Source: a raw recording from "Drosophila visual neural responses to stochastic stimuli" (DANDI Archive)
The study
The authors image neurons of the motion-detection circuit in the optic lobe of living fruit flies viewing visual stimuli. They alter ion channel expression in single cell types to ask how the timing of excitatory and inhibitory inputs affects the speed tuning of motion detection. Mi1 neurons are excitatory medulla inputs to T4, the direction-selective cells for light edges.

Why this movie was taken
It is one of many recordings, here from a female control fly with no manipulation listed (Mi1_GC6f); other flies in the set overexpress the potassium channel slowpoke in Mi1. The single grey panel is two-photon fluorescence (930 nm excitation) of GCaMP6f in Mi1 neurons, brighter when calcium rises. The clip is an excerpt (raw frames 7603-8382 of 11576), 4 raw frames averaged per movie frame, about 0.31 s apart, 0 to 59.69 s, using the stated 13 Hz rate (a series header says 3 Hz, taken as an error). Contrast is fixed, with 1 px smoothing. Stored frames appear already motion-corrected, so black margins and jumps can occur; bleaching is uncorrected. Horizontal stripes or uniform flicker are probably stray stimulus light. What was shown and when is not stored. Scale is not recorded; the view may be rotated or mirrored. No structures are labelled. The clip was not chosen for its content and may be uneventful.

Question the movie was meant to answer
Does calcium in control Mi1 neurons change over time during a visual-stimulus session, and if so, where and how fast?

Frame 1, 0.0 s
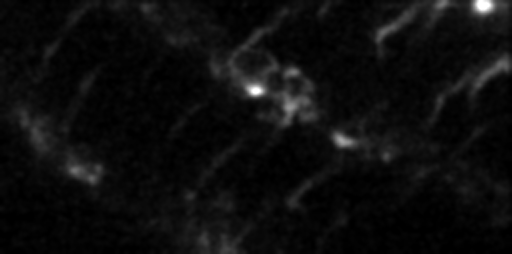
The cells here are Mi1 neurons, which carry the brightening (ON) signal through the fly's medulla. Other work shows that each visual column has one Mi1, with a cell body in the outer cortex and an axon that descends through the medulla, branching mainly in layers M1, M5 and M9-10. Its largest input is L1, whose glutamate inhibits Mi1. Brightening reduces that inhibition, so Mi1 depolarises, calcium enters, and acetylcholine release excites T4 dendrites in M10. Mi1 keeps its ON responses when it alone loses the glutamate receptor GluClα, so parallel routes, including GABA, also shape them (PMC6845231). GCaMP6f reports the calcium, so this control recording probes the timing of one excitatory input to motion detection.

Thin, roughly parallel processes, probably Mi1 axons, cross between two patchy, oblique bands that are probably arbor layers. Which layers these are cannot be told. In the central band, two neighbouring structures form loops around dark centres. They may be arbors wrapping a column core, though cell bodies with indicator excluded from the nucleus would look similar.

Signal is already unequal, with a compact spot below the larger loop far outshining the faint axons. One frame cannot separate raised calcium from dense membrane, strong expression or better focus, so activity has to be judged from change at each site.

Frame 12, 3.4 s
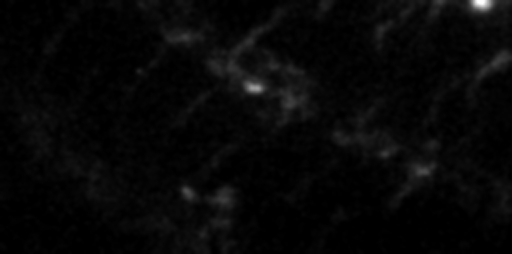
Mi1 calcium probably falls across the whole visible population at the end of this interval, in tissue that is also shifting through the focal plane. Over the first 2.8 s the two loops stay fairly steady. Meanwhile, arbor patches at both ends of their band slowly emerge and the lower-left arbors fade. Neurites trading places like this suits slow movement better than calcium.

Between 2.8 and 3.4 s the loops, the arbors of both bands and the thick axons above them lose roughly 40 to 70% of their signal together, and the compact spot below the larger loop weakens too. A darkening stimulus could do this: L1 would release more glutamate, Mi1 would hyperpolarise, and GCaMP6f would decay within a fraction of a second. A loss shared by so many neurites, whether sharply focused or not, favours calcium, although defocus may add to it.

Two small patches in the lower band do not join the fall and stand out more clearly as it happens, while one axon segment below the central band disappears and another stays visible. The patches may be neurites coming into focus, or may belong to cells that do not follow Mi1.

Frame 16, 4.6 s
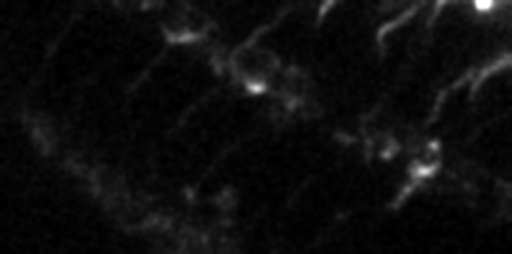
Mi1 calcium probably recovers across much of the population, and one arbor at the end of the central band, probably in a single column, gains most. Over about 1.2 s that arbor and the axon leaving it more than triple in signal, with the processes approaching from the other side. The arbor at the band's opposite end and the thick axons above the band rise about two and a half times, and the larger loop changes little. In the last 0.3 s nearly every neurite gains about 20 to 60% in unchanged outlines, as ON drive reaching many columns would produce, at a speed GCaMP6f can report.

The end column's extra gain is harder to read. Its compact base holds its place as it brightens, which allows a real calcium rise. However, the approaching axons go from faint blur to sharp lines, and a knob and partial ring emerge above the base, as if more of the cell were entering the focal plane. The lower-left arbors also return, mostly by 4.6 s, as the two small lower patches lose a little signal. So the tissue is probably shifting as well, perhaps with tilt.

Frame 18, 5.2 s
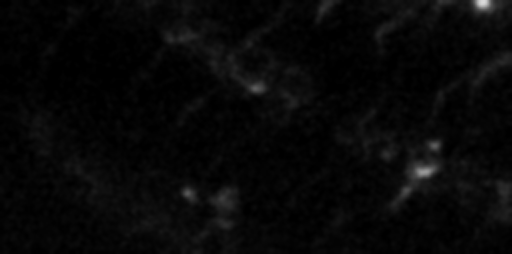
Calcium probably falls again across the Mi1 population over about 0.6 s. The loops, the compact spot, the lower-left arbors and the thick axons all lose about half to two thirds of their signal while keeping their outlines. Renewed L1 inhibition would lower calcium in many columns together like this, and GCaMP6f could follow it. Movement alone would have to defocus neurites across the field by nearly the same fraction without changing their shapes.

As at 3.4 s, the two small lower patches do not follow: they brighten by about a quarter. They may belong to neurites moving into focus or to cells of opposite response, so they do not rule out a shared calcium fall. They do show that the excitation light has not simply dimmed.

The arbor that brightened earlier at the end of the central band loses only about a third of its signal, along with its outgoing axon, while its immediate neighbour nearly disappears. Adjacent Mi1 cells view different points in space, so drive may have persisted in this one column, but tilted motion could also spare it.

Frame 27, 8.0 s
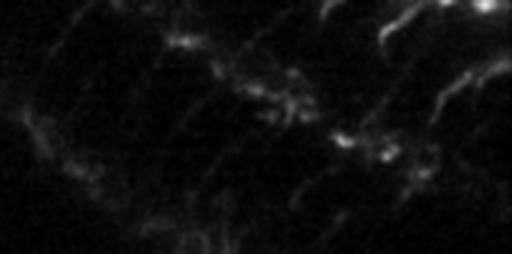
Calcium probably falls first in the Mi1 column at the end of the central band, then more widely, before many Mi1 arbors and axons brighten abruptly. After a small further rise at 5.5 s, that column's arbor loses about a quarter of its signal by 6.5 s while the compact spot gains about a third, so the early fall is local. Waning drive to one column could cause it, though slow tilt remains possible. From 6.5 to 7.4 s the column fades to a faint remnant in much the same place, and the spot, the thick axons and the lower-left arbors lose more than half of their signal with it. The two small lower patches do not follow; they are briefly brighter at 7.1 s. This second stage therefore looks like a shared fall under renewed L1 inhibition.

Between 7.4 and 8.0 s, axons above the central band brighten along unchanged paths, as ON-driven relief from L1 inhibition would produce. Yet the lower patches lose half of their signal, a branched cluster replaces the loops and a new bright bead appears beside the column's neighbour. The plane therefore shifted as well, and how much of the rise is calcium remains uncertain.

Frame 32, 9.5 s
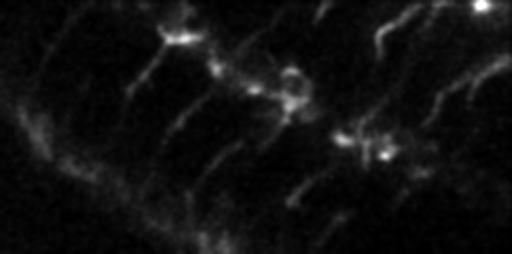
Several Mi1 columns probably gain calcium late in this interval, after the tissue settles back into a familiar plane. From 8.0 to 8.6 s the change is mainly refocusing: the branched cluster gives way to one loop on a bright base, and the arbor at the far end of the central band gains a horned outline with a thin axon below it. The loop's base makes almost all of its gain by 8.9 s.

From 8.9 to 9.5 s those outlines hold nearly still, yet the horned arbor gains about a third, the compact spot about 40%, and the arbor between them nearly 70%, and their axons toward the lower band brighten along fixed paths. The lower-left arbors strengthen too, while the loop's base barely changes. ON-driven relief from L1 inhibition could raise calcium in neighbouring columns like this. The ramp is slow for GCaMP6f, so drive would have to build gradually.

However, axons above the band barely change, and the end column has lost its ring and dimmed since 8.0 s. Separate columnar inputs could explain that, but so could residual tilted drift.

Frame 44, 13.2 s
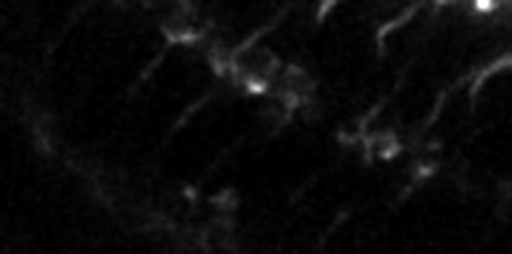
Mi1 neurites in the middle of the central band gain signal together, then calcium probably falls across the population. From 9.5 to about 11.1 s the arbor beside the horned one, the axon below it and the neighbouring compact spot all brighten. The arbor drops by about a fifth at 11.4 s, while the spot holds near its peak until about 12 s in the same position and outline. Neighbouring columns viewing different points in space could lose drive at different times like this. However, the larger loop and an axon above the band emerge alongside the spot, so these cells are also entering the focal plane, and a rise this slow for GCaMP6f suits drift as well as gradually building drive.

After a gradual decline, most neurites lose a quarter to a half of their signal between 12.9 and 13.2 s in nearly unchanged outlines. Axons, arbors of both bands and the end column, which had been reappearing, all take part. Renewed L1 inhibition could do this at a speed GCaMP6f can follow. The two small lower patches brighten meanwhile, for a third time at such a fall. The bead loses more than its neighbours, so a plane shift may contribute.

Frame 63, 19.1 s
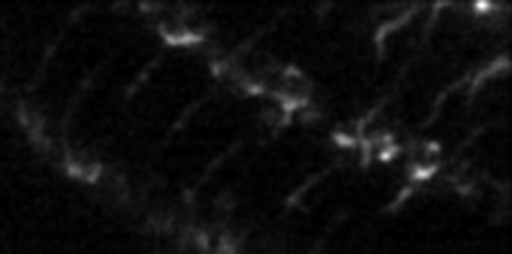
Mi1 calcium probably fluctuates across the population here, while the column at the end of the central band gains most. After most axons and arbors dim by 14.2 s, many neurites recover together at 15.1 s. The end column's arbor base and outgoing axon then brighten along fixed paths, more than quadrupling by 16.6 s. It is not alone: the compact spot swings down at 16.0 s and back up at 16.6 s, and in the last 0.3 s of that rise every main arbor and the thick axons gain about a quarter to a half in unchanged outlines. ON drive shared by many columns would do this. A knob strengthens above the end column's base, so tilt may account for part of its larger gain.

By 18.2 s the compact spot and many axons dim, while this column stays comparatively bright. Movement then dominates by 19.1 s: the lower patches lose much of their signal, the bead and smaller loop reappear, and a U-shaped lower-band arbor emerges with a thin axon leading into it. This broad brightening therefore cannot be read simply as a population-wide calcium rise.

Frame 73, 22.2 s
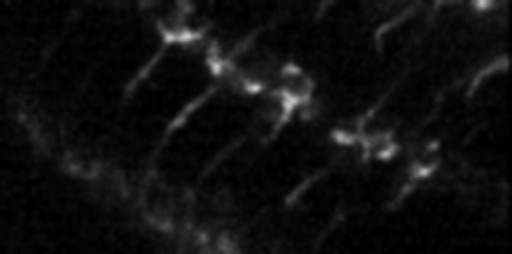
Mi1 cells along the central band probably gain calcium together at the end of this interval, after a slower shift of the tissue. From 19.1 to 21.2 s, the axon leaving the horned arbor and its neighbour change from faint fragments into longer, continuous lines. Meanwhile, the U-shaped lower-band arbor that had just emerged blurs, its thin input axon disappears, and axons above the other end of the band weaken. This exchange fits drift or tilt, supporting the earlier view that the arbor's appearance was movement.

Most Mi1 signal dips at 20.6 s, by 15 to 40% in the central band and the thick axons and by more in the lower-left arbors. The middle axon and its arbor hold steady, but they are gaining signal throughout, so a shared calcium fall may be masked there by refocusing.

From 21.5 to 22.2 s, the smaller loop's base, the compact spot beside it, the neighbouring arbors and the end column brighten by about 20 to 50% with nearly fixed outlines. That 0.6 s rise is compatible with GCaMP6f reporting ON drive. The thick axons above the band gain little, and some arbors sharpen slightly, so refocusing may still contribute.

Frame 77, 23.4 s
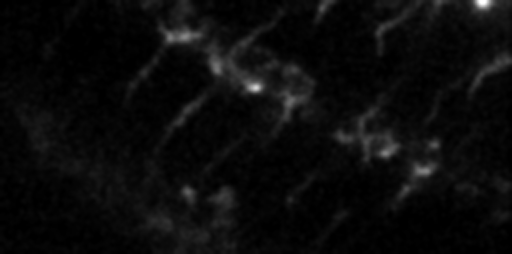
Calcium probably falls across the Mi1 population at the end of this interval, after slower movement has begun to change which arbors are in focus. From 22.5 to 23.1 s the smaller loop's base, its axon and the bead dim, while the compact spot brightens by about a fifth. The larger loop re-emerges around the spot and an axon above it sharpens, so that arbor is probably becoming better centred, with column-specific ON drive a possible addition.

Between 23.1 and 23.4 s the pattern changes. The compact spot, the end column, every main arbor and the thick axons lose a quarter to nearly 40% of their signal together in unchanged outlines, and the lower-left arbors blur into the background. Renewed L1 inhibition would lower calcium in all these columns at once, and GCaMP6f could follow it. The two small lower patches brighten by about a third at the same moment. They have now done the opposite of the main arbors at several sharp falls, so they may lie on cells that do not respond like Mi1, though neurites rocking into focus remain possible.

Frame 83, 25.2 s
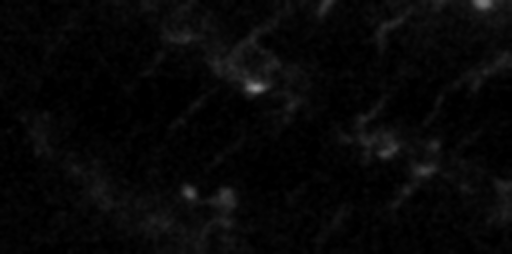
Mi1 signal fluctuates across the population as slow movement takes one side of the central band out of focus. The smaller loop, its outgoing axon and the bead lose most of their signal by 24.3 s, and the horned arbor and its axon follow. Longer stretches of axon emerge above the other end of the band, and the larger loop forms a clearer ring, so the tissue is probably tilting.

Faster changes are shared by nearly all neurites. After a dip at 23.7 s, arbors and axons gain about 20 to 80% by 24.0 s, then lose most of that by 24.3 s in the same outlines. The compact spot takes part in both steps rather than staying bright. Rapidly changing luminance could produce such swings through L1, at a speed GCaMP6f can report.

Between 24.9 and 25.2 s the spot and most arbors and axons dim by about a third to a half. The two small lower patches stay visible and one brightens as a thin process between them emerges. A shared calcium fall explains the main neurites better than defocus does, but it does not explain the patches, which may be refocusing or may belong to other cells.

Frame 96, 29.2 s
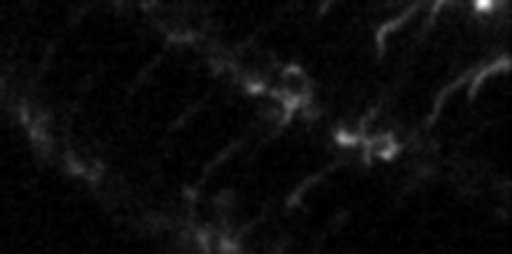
Most Mi1 arbors and axons brighten briefly together, probably with calcium, then tissue movement brings a different set of neurites into focus. After a further dip at 25.8 s, the compact spot, the end column and the thick axons above the band rise two- to fourfold by 26.5 s in much the same outlines. Most lose about a third to a half of that by 26.8 s. A short ON drive shared by many columns would produce this, and GCaMP6f could report it. The two small lower patches do the opposite, dimming by about a quarter and then recovering. Their smaller, opposite change rules out a simple change in excitation light, but whether they move in focus or respond differently from Mi1 cannot be told.

By 28.0 s the end column's base and outgoing axon are nearly gone, while the bead beside its neighbour emerges and strengthens. The smaller loop and its axon then brighten mainly between 28.6 and 29.2 s, as the U-shaped lower-band arbor faintly appears. The bead and this arbor also arrived together at 19.1 s, so the brain has probably returned to a similar position. The loop's abrupt rise may include column-specific calcium, as the neighbouring horned arbor gains much less.

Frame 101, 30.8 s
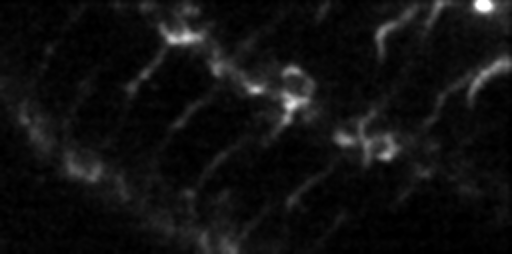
Mi1 columns from the smaller loop to the horned arbor probably gain calcium, with movement back into focus contributing. The loop's base and outgoing axon keep brightening after 29.2 s without interruption, jumping by about half at 29.8 s. The horned arbor and its axon climb from near-invisibility, mainly between 29.8 and 30.5 s, and the axon between them strengthens too. From 30.2 s these outlines mostly hold while signal rises in arbors and axons alike, as ON drive relieving L1 inhibition would produce. The thick axons above the band and the U-shaped lower-band arbor also brighten over the interval. Still, a climb of more than a second is slow for GCaMP6f.

The bead peaks at 29.5 s and then loses about a quarter of its signal as the horned arbor emerges, while the ring beside it gains modestly. Separate columnar inputs could do this, but tilt fits at least as well. The horned arbor's later rise weakens the argument that the loop's brightening at 29.2 s was column-specific, since focus may simply have reached the arbor later.

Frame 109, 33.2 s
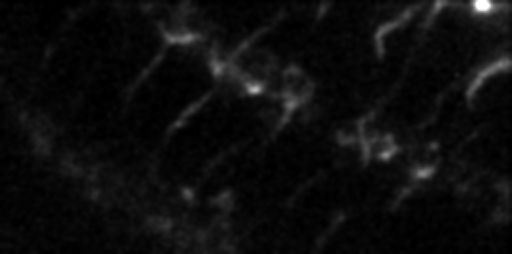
Mi1 neurites in the middle of the central band gain signal first, then movement changes which arbors are in view while calcium probably falls. Until about 32.3 s the compact spot and middle axon brighten, with a brief interruption in the spot at 32.0 s when the smaller loop also changes outline. Rising ON drive could contribute, but an axon above the band also emerges and the larger loop starts to appear, so these cells are probably becoming better centred in the focal plane.

Between 32.3 and 32.9 s the end column's base, knob and outgoing axon reappear with the two small lower patches, while the bead and the U-shaped lower-band arbor fade. This exchange fits movement. From 32.9 to 33.2 s the compact spot, both loops, the horned arbor, the lower-left arbors and the thick axons dim together by about 20 to 40% in similar outlines, as a shared calcium fall would produce. The end column holds its signal and the patches brighten further, so column-specific drive or continuing refocus must offset the fall there. Because this column returned in step with an exchange of neurites, part of its large gain before 16.6 s may also have been refocusing.

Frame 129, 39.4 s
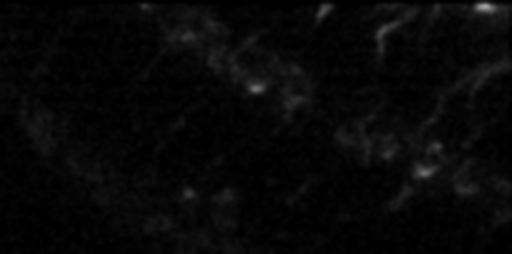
The Mi1 column at the end of the central band brightens and stays bright for several seconds, while shared calcium changes probably pass through the whole population. By 34.2 s the column's base, knob and outgoing axon strengthen along fixed paths and stay bright until about 37.2 s, while the middle axon fades and the two small lower patches persist. Column-specific ON drive could hold calcium up like this. But the knob gains the most, and a thin process approaching the column sharpens into a continuous line, so tilt probably contributes.

The clearest shared event comes at 36.9 s: nearly all arbors and axons lose about 20 to 50% of their signal within 0.3 s and most recover within the next 0.3 s in the same outlines, while the patches hardly change. A brief darkening acting through L1 would do this, at a speed GCaMP6f can follow.

A slower decline follows and deepens by 39.4 s, in the end column as elsewhere. This time the patches also fade from their earlier level, and the horned arbor blurs out, so calcium and defocus probably both contribute.

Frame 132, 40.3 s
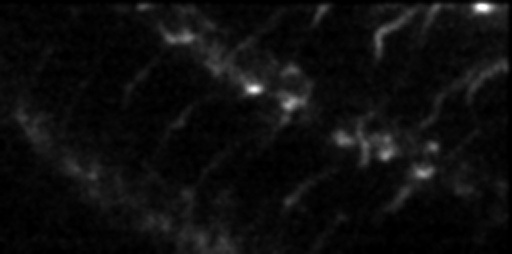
Most Mi1 arbors and axons recover in under a second, and returning ON drive is probably the main cause, with some refocusing. The compact spot climbs steadily from 39.4 to 40.3 s to about two and a half times its starting signal without changing position. The end column's base, its neighbour and the thick axons above the band rise by about 60% or more along their existing paths, so the recovery includes every main column. Relief from L1 inhibition would act on all of them together, and GCaMP6f could follow a rise this fast. The two small lower patches stay near the low level they reached in the preceding dimming, so they do not share the recovery.

Other changes point to refocusing. The bead and the smaller loop's base gain more than threefold. The loop's outline sharpens by 39.7 s, blurs at 40.0 s and sharpens again, while the horned arbor and several axons below the band gain clear outlines. Gains this unequal, from 60% in one column to nearly fourfold in another, probably combine a shared calcium rise with tilt or with stronger drive to some columns.

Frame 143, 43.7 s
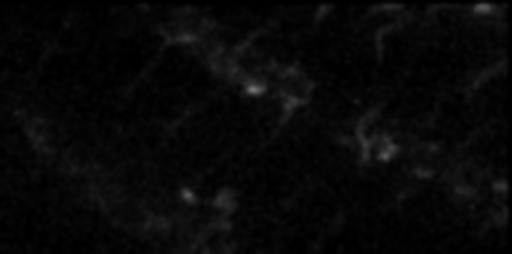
Mi1 signal first builds along one side of the central band, then calcium probably falls almost everywhere. From 40.3 to 41.5 s the horned arbor, the smaller loop's base and their outgoing axons brighten along fixed paths, as ON drive would produce. The compact spot barely changes meanwhile, and the end column's base and axon fade by more than half. Separate columnar inputs could account for that split, but the middle axon also lengthens, and by 42.5 s it can be traced toward the lower band, so tilt probably contributes.

Most signal holds until 43.1 s, although the bead is already fading, and then falls in two quick steps: by 43.7 s the compact spot, the thick axons, the end column and the arbors of both bands have lost about 40 to 70%. Many dimmed neurites keep their outlines, so renewed L1 inhibition lowering calcium across the population is the best reading, and GCaMP6f could follow it. The two small lower patches brighten at 43.4 s and another patch emerges beyond the end column. These may be neurites drifting into focus or cells that respond differently, so some defocus is possible, but they do not argue against a shared calcium fall.

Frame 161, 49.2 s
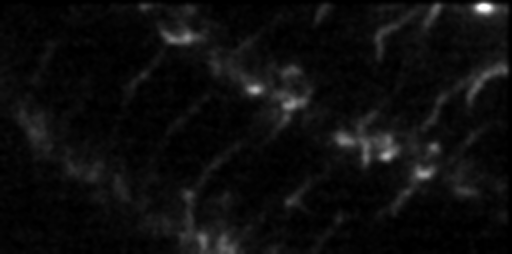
The Mi1 population flickers repeatedly, probably as calcium follows a rapidly changing ON drive, before tissue movement brings in another set of neurites. Between 43.7 and 47.1 s arbors, the thick axons above the band and the lower-left arbors peak together near 44.0, 44.9, 45.5, 46.5 and 47.1 s, with falls between. At 45.2 s, for example, all lose about 35 to 50% within 0.3 s, and most recover it by the next frame in the same outlines. The two small lower patches do not share these swings and often change slightly in the opposite direction. Fluctuating luminance acting through L1 would drive columns in step like this. Slower tilt runs underneath, because the end column's knob and axon emerge as the smaller loop blurs.

Most signal wanes by 48.0 to 48.3 s, including the patches, though the end column stays relatively bright. By 49.2 s the horned arbor, smaller loop, its outgoing axon and the bead have brightened sharply, and arbors at the near end of the lower band have replaced the patches. The bead last returned near 40 s and before that near 29 s, so the brain has probably come back to a similar position. The U-shaped lower-band arbor seen at those earlier returns is indistinct this time.

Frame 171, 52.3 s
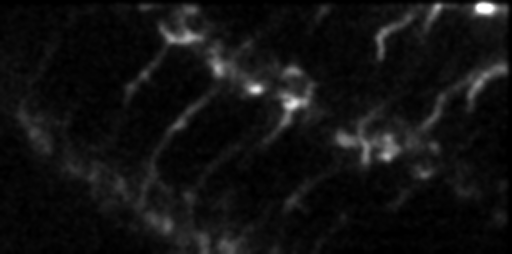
Several Mi1 columns probably gain calcium together at the end of this interval, after a slower tilt brings another column back into focus. From 49.2 to 50.8 s the horned arbor and the smaller loop brighten with their outgoing axons. Between 50.2 and 50.8 s the arbor next to the horned one becomes compact, and the middle axon, last clear at 42.5 s, returns as a long line toward the lower band. That axon stays sharp as the end column fades and arbors in the lower band weaken, so movement probably explains this exchange.

Most main arbors dim at 51.1 s, and the compact spot between the middle arbor and the smaller loop wanes until 51.7 s, then rebounds by 52.3 s without moving. In the last 0.3 s of that rebound the arbors, the thick axons above the band, the lower-left arbors and the faint end column all gain about 15 to 50% in mostly unchanged outlines. ON drive relieving L1 inhibition across the population would do this, at a speed GCaMP6f can report. The end column remains dim overall, probably because it is out of focus. Slight refocusing remains possible, since the middle axon also lengthens.

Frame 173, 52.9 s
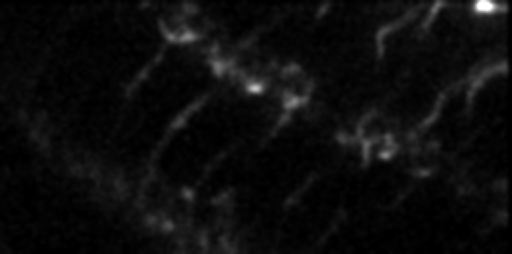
Calcium probably falls across the Mi1 population, ending the rise just seen at 52.3 s. The decline is modest by 52.6 s and steeper by 52.9 s, when most neurites have lost about a third to a half of their signal. The ring-shaped arbors, their outgoing axons, the thick axons above the band and the dim end column all take part along nearly fixed paths, as renewed L1 inhibition would produce, and GCaMP6f could follow a fall this fast. The compact spot falls much less than the ring base beside it, so any loss of drive need not be equal across columns, or slow refocusing partly offsets it there.

The lower-left arbors blur into the background, while the two small lower patches emerge and brighten by about 40%, and a thin process above the band can be traced farther. A shared calcium drop does not explain those gains. The bead also loses more than its neighbours, as it has at similar moments about 10 s apart, so a slow shift of the tissue probably coincides with the calcium fall. Rise and fall together last under a second, as a brief ON drive would, though a passing change of focus may add to them.

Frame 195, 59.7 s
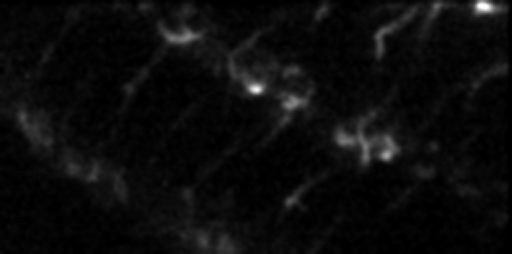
Slow movement of the tissue shifts which Mi1 columns are in focus, while shared calcium changes probably continue on top of it. At 53.5 s most visible arbors and the thick axons brighten briefly and then fall back. By 55.1 s the horned arbor, smaller loop and bead have faded, while the compact spot holds, so this slower loss is not a uniform calcium fall. By 56.3 s the end column's base, knob and outgoing axon brighten together while the ring changes little and the lower patches persist. Local ON drive could do this, but the knob's emergence again suggests tilt. At 56.9 s nearly all arbors and axons lose about 20 to 35% together, as a shared calcium fall would produce.

The end column partly recovers at 57.5 s and is nearly lost by 58.5 s, when the patches are dim too. The bead starts to return at 58.8 s, and by 59.7 s the horned arbor and smaller loop are back, but the end column is not and the patches largely vanish. The bead's earlier returns also came about 10 s apart, which favours a recurring brain position for this slow exchange. The movie therefore supports two layers of change in Mi1: slow refocusing, and faster fluctuations that are probably calcium.

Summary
Mi1 neurons carry brightening signals from L1 to T4. In other work, L1 glutamate inhibits Mi1 and light relieves that inhibition, with GABA pathways also contributing (PMC6845231), so GCaMP6f should brighten as calcium enters along the Mi1 axon and arbors. Here, axons cross between two probable arbor bands, and their signal changes on two time scales.

Fast changes, over 0.3 to 0.6 s and recurring irregularly about every 2 s, are shared by nearly all neurites. Arbors of both bands, thick axons and the end column rise or fall together by similar fractions and largely keep their outlines, as at 4.6–5.2, 13.2, 23.4, 36.9, 45.2 and 52.9 s. They do not track sideways motion. A population-wide calcium signal is the best reading.

Slow changes repeat about every 10 s. The bead, smaller loop and horned arbor brighten near 8, 19, 29, 40, 49 and 59 s and fade near 3, 13, 23, 33, 43 and 53 s, as other neurites come and go. This cycle accompanies a small sideways shift of the tissue, so movement through the focal plane probably drives much of it.

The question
Yes, probably, for the fast component. Fluorescence rises and falls along the whole Mi1 network, often by about 20 to 50% within 0.3 s. The dip at 36.9 s and the flicker from 43.7 to 47.1 s are the clearest cases. Two small lower-band patches do not follow these changes and often go slightly the other way, so dimming of the laser cannot explain them.

Slower, column-specific changes are less certain. The end column's fall from 5.5 to 6.5 s was local, but the later part, to 7.4 s, was shared. Its long bright period until about 37.2 s may combine drive and tilt. Without stimulus times or a calcium-independent marker, neither ON responses nor true calcium kinetics can be established, and fast axial twitches cannot be fully excluded.

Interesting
1. Mi1 columns fluctuate almost in step on the fast scale. A full-field, randomly varying stimulus would do this by changing L1 release in all columns at once. I am fairly confident the change is shared and moderately confident it is calcium. Stimulus logs would test it by reverse correlation; darkness should abolish it.

2. The 10 s cycle is regular, and some columns in a second recording from the same fly also vary with a period near 10 s, some in opposite phase. A body rhythm moving the brain or a repeated stimulus could cause it. The end column does not keep this rhythm: its main peaks, near 4.6, 17, 35, 47 and 56 s, are less regular. Confidence in the repetition is high, in its cause low. Co-expressed tdTomato and volumetric imaging would separate movement from calcium.

3. The two lower patches brighten during many shared falls. They may be neurites rocking into focus or other labelled cells that respond to darkening. Confidence is low; a z-stack and brief full-field ON and OFF flashes would decide. Some central-band arbors also form rings around dark centres, perhaps wrapping a column core, though cell bodies excluding indicator from the nucleus remain possible; a nuclear label would tell.

